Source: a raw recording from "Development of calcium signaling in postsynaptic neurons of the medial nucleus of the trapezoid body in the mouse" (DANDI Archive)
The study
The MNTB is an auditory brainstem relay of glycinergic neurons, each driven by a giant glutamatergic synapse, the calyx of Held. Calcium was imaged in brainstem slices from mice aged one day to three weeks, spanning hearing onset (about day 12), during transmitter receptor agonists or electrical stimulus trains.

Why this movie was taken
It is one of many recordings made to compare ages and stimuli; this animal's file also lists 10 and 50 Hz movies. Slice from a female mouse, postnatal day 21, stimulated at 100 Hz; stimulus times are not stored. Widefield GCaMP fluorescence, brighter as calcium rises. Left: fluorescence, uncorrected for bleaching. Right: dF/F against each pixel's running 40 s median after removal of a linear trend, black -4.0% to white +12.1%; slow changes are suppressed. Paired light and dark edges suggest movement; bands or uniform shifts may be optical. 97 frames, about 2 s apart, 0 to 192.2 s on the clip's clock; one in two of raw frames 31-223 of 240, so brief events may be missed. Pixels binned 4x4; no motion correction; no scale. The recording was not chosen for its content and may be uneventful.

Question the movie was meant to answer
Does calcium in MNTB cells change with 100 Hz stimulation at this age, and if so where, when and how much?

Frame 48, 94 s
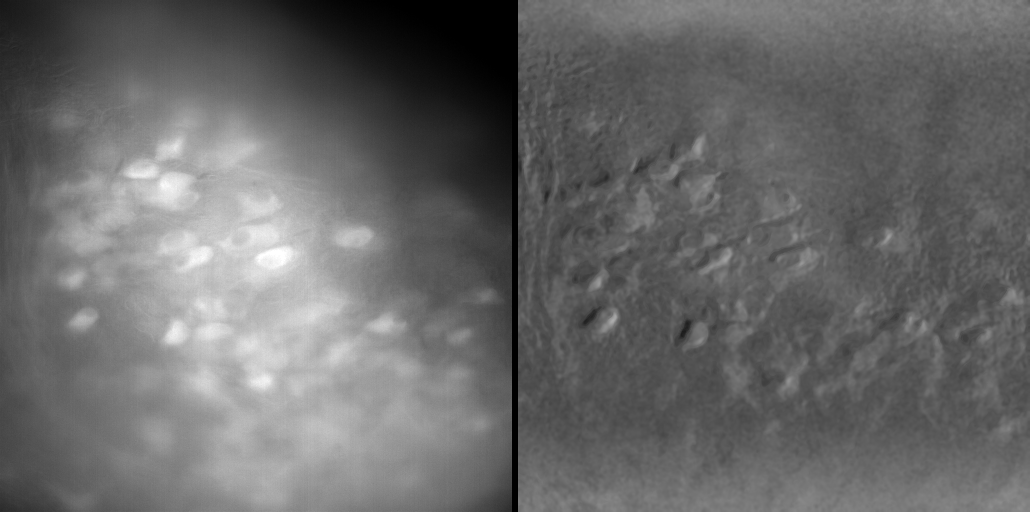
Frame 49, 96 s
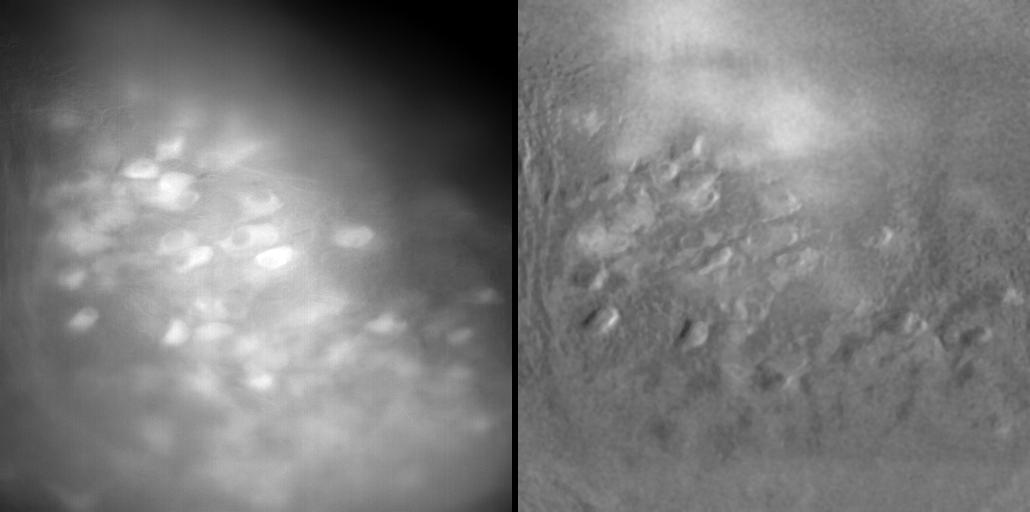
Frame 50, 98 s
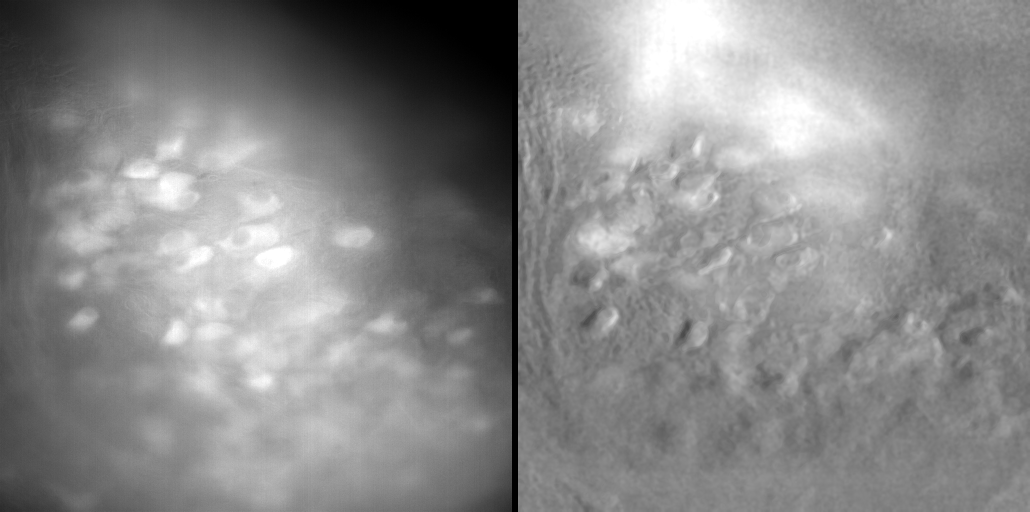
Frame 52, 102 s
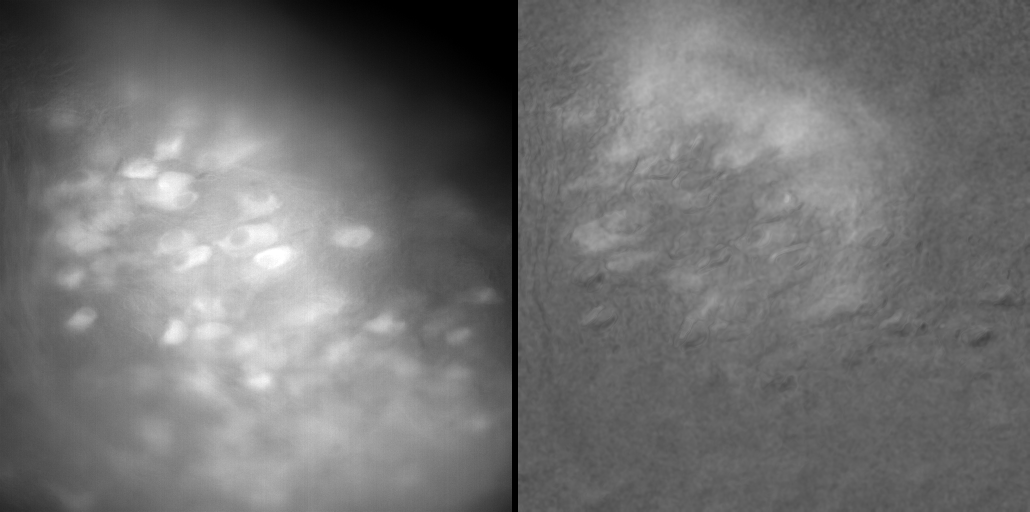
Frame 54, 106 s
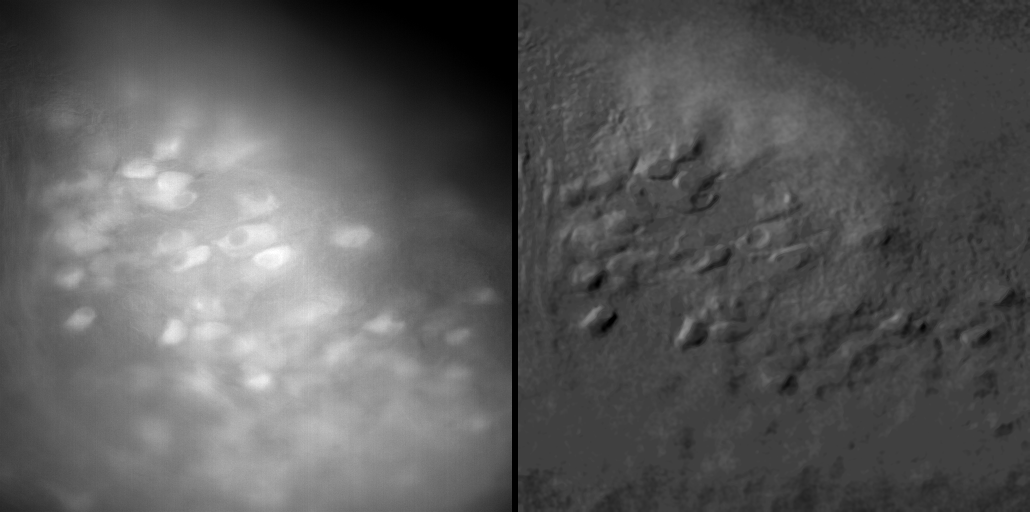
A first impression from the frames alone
Abrupt regional rise that peaks at 98 s and only half decays, at the likely time of the train. Seen: a smooth cloud without paired edges grows from 94 to 98 s to at least 12% dF/F. Its excess over distant tissue goes from about 2% (92 s) to 11% (98 s), then 5% (110 s). Other recordings in the dataset brighten at about the same clock time. Inference: calcium in axons, dendrites or deeper cells recruited by the 100 Hz train may produce the quick part, with a mechanical or focus change under it. At P21, when somatic calcium should be well limited, a signal mainly outside the somata would be informative. Confidence that it is calcium is low to moderate.

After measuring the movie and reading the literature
Evoked calcium rise blurs beyond the focused cells
In one brainstem slice from a three-week-old mouse, fluorescence rose by about 10% over 4-6 seconds in one region, probably the calcium response to the stimulus train; most of the rise is a diffuse glow shared by focused cells and the tissue around them, and only 8 of 40 focused cells clearly rose above it.

The tests that would settle this could not be run: the stimulus time is not stored, and there is no reference dye, TTX or unstimulated control. What follows is a probable reading of one slice.

MNTB neurons are driven by a giant synapse, and the source study asked how their calcium follows stimulus trains as hearing matures. The first reader saw a cloud brighten at 94-98 s in a P21 slice and wondered whether calcium was rising outside the cell bodies.

The brightening is real. After registration the core gains about 10% between frames 47 and 50, 8-8.5% relative to same-row tissue, against a pre-event sd of 0.1-0.4%. It is the largest regional step of 94 in the movie. Nine tiles shift by no more than 0.15 px during the rise, so lateral motion did not make it; axial motion remains possible.

Timing favours stimulation. In both other testable 100 Hz movies the largest regional step falls in the same frame range; a third cannot be judged. Both of those slices move during the rise, so they support timing only, and a stimulus-evoked movement would share it. The paper used 5 s trains imaged at 1 Hz, which suits a rise of 4-6 s and a decay constant near 8 s.

The claim that the signal avoids the cell bodies needs narrowing. Eight of 40 segmented cells rise at least 39 counts beyond their ring, more than at any other moment, and one falls. In the 24 cells lying in the brightened area, the ring gains a median 93% of what the cell gains. The simplest reading is widefield blur from responding cells out of focus, with their processes, plus a minority of focused responders. Calyces are unlikely sources because the indicator is driven by GlyT2-Cre. Whether the glow is somata, dendrites or axons is untested.

The incomplete decay is not secure. Core brightness returns to its earlier level by frames 56-60; the excess persists because reference tissue dims by about 5%. A slow regional component begins before the rise and grows late in the movie, with changes in sharpness and position. Cell steps correlate weakly with some of these drifts (r up to 0.41), so focus contributes and may contribute to the event.

The response itself is already in the paper: mean P21 response at 100 Hz is 10.7% (Table 3). Its spatial pattern is not in the parts I read. The useful caution is that, with no background correction described, a somatic ROI in this slice would mostly report light shared with surrounding tissue. Optical sectioning, a reference dye and TTX would decide.

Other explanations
1. Focus or tissue deformation alone (about 13%). For: brightness and sharpness vary together over frames 38-57; 1 px motion follows at frame 51; both repeats move; weak positive cell-step correlations with some drift steps. In-plane shift does not exclude axial shift. Against: the step is abrupt and regional, brightens selected cells while bright neighbours follow their surroundings, and falls in the same frame range as in two other slices. A stimulus-evoked axial movement would share the timing too, so timing alone does not refute it.
2. Stimulus-evoked swelling or light-scattering signal as main cause (about 5%). For: evoked intrinsic signals in slices peak at about 2.5 s and last about 6 s (PMC3585794). Against: it would have to reach about 10% and outline individual cells.
3. Illumination bands (under 2%). Against: bands span whole rows; the excess survives a same-row reference.
4. Within the calcium reading, dendrites or glycinergic axons as the main source of the diffuse part (about 15%). Presynaptic calyces are unlikely because the line is GlyT2-Cre, though its Cre activity is described as unknown in level.

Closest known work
Nearest: PMC13679670 (opened), the same experiment and probably the same response, as a mean of somatic ROIs. Left as new: only the map, i.e. that in this slice the shared glow makes up most of the rise over focused cells. PMC7647397 (opened, passages): modelled widefield GCaMP signal mixing somata, dendrites, axons and scattered light in cortex; same principle, different tissue. PMC3585794 (opened, passages): afferent-evoked intrinsic optical signal in hippocampal slice, no indicator. PMC13197447 (opened, passages): non-calyceal excitatory inputs on MNTB somata and dendrites facilitate during trains in gerbil and shrew; electrophysiology, no calcium map seen in the passages. PMC4114201 (not opened, search abstract): glycinergic VNTB input to MNTB, another possible labelled source.

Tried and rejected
Other gamma tested and fits worse. SVD first component mixes quick step and slow pedestal, and a two-map fit left them mixed (the 'slow' map steps up at frame 51), so neither was used to separate them. Gradient/brightness regression explains 9% of the fine structure of the quick map; residual not pursued. Per-cell steps compared with every other 3-frame step and with focus-type steps; falls of at least 39 counts in 10 cells at frames 51-54 coincide with motion and were not read as decay. Display and sampling: one-in-two subsampling cannot create a rise over several frames but can hide its true onset and peak; 4x4 binning and 1.5 px smoothing blur too little to make the cloud; the right panel's running median and detrending can distort decay and create dark phases, so all numbers come from the left panel; rigid registration can leave edge residue at frames 51-53 but not during the near-still rise. Stimulus time not recoverable; 10 and 50 Hz movies of this animal not available. The AMPA movie shows a slow large rise with the same imaging but is from another recording at P14.

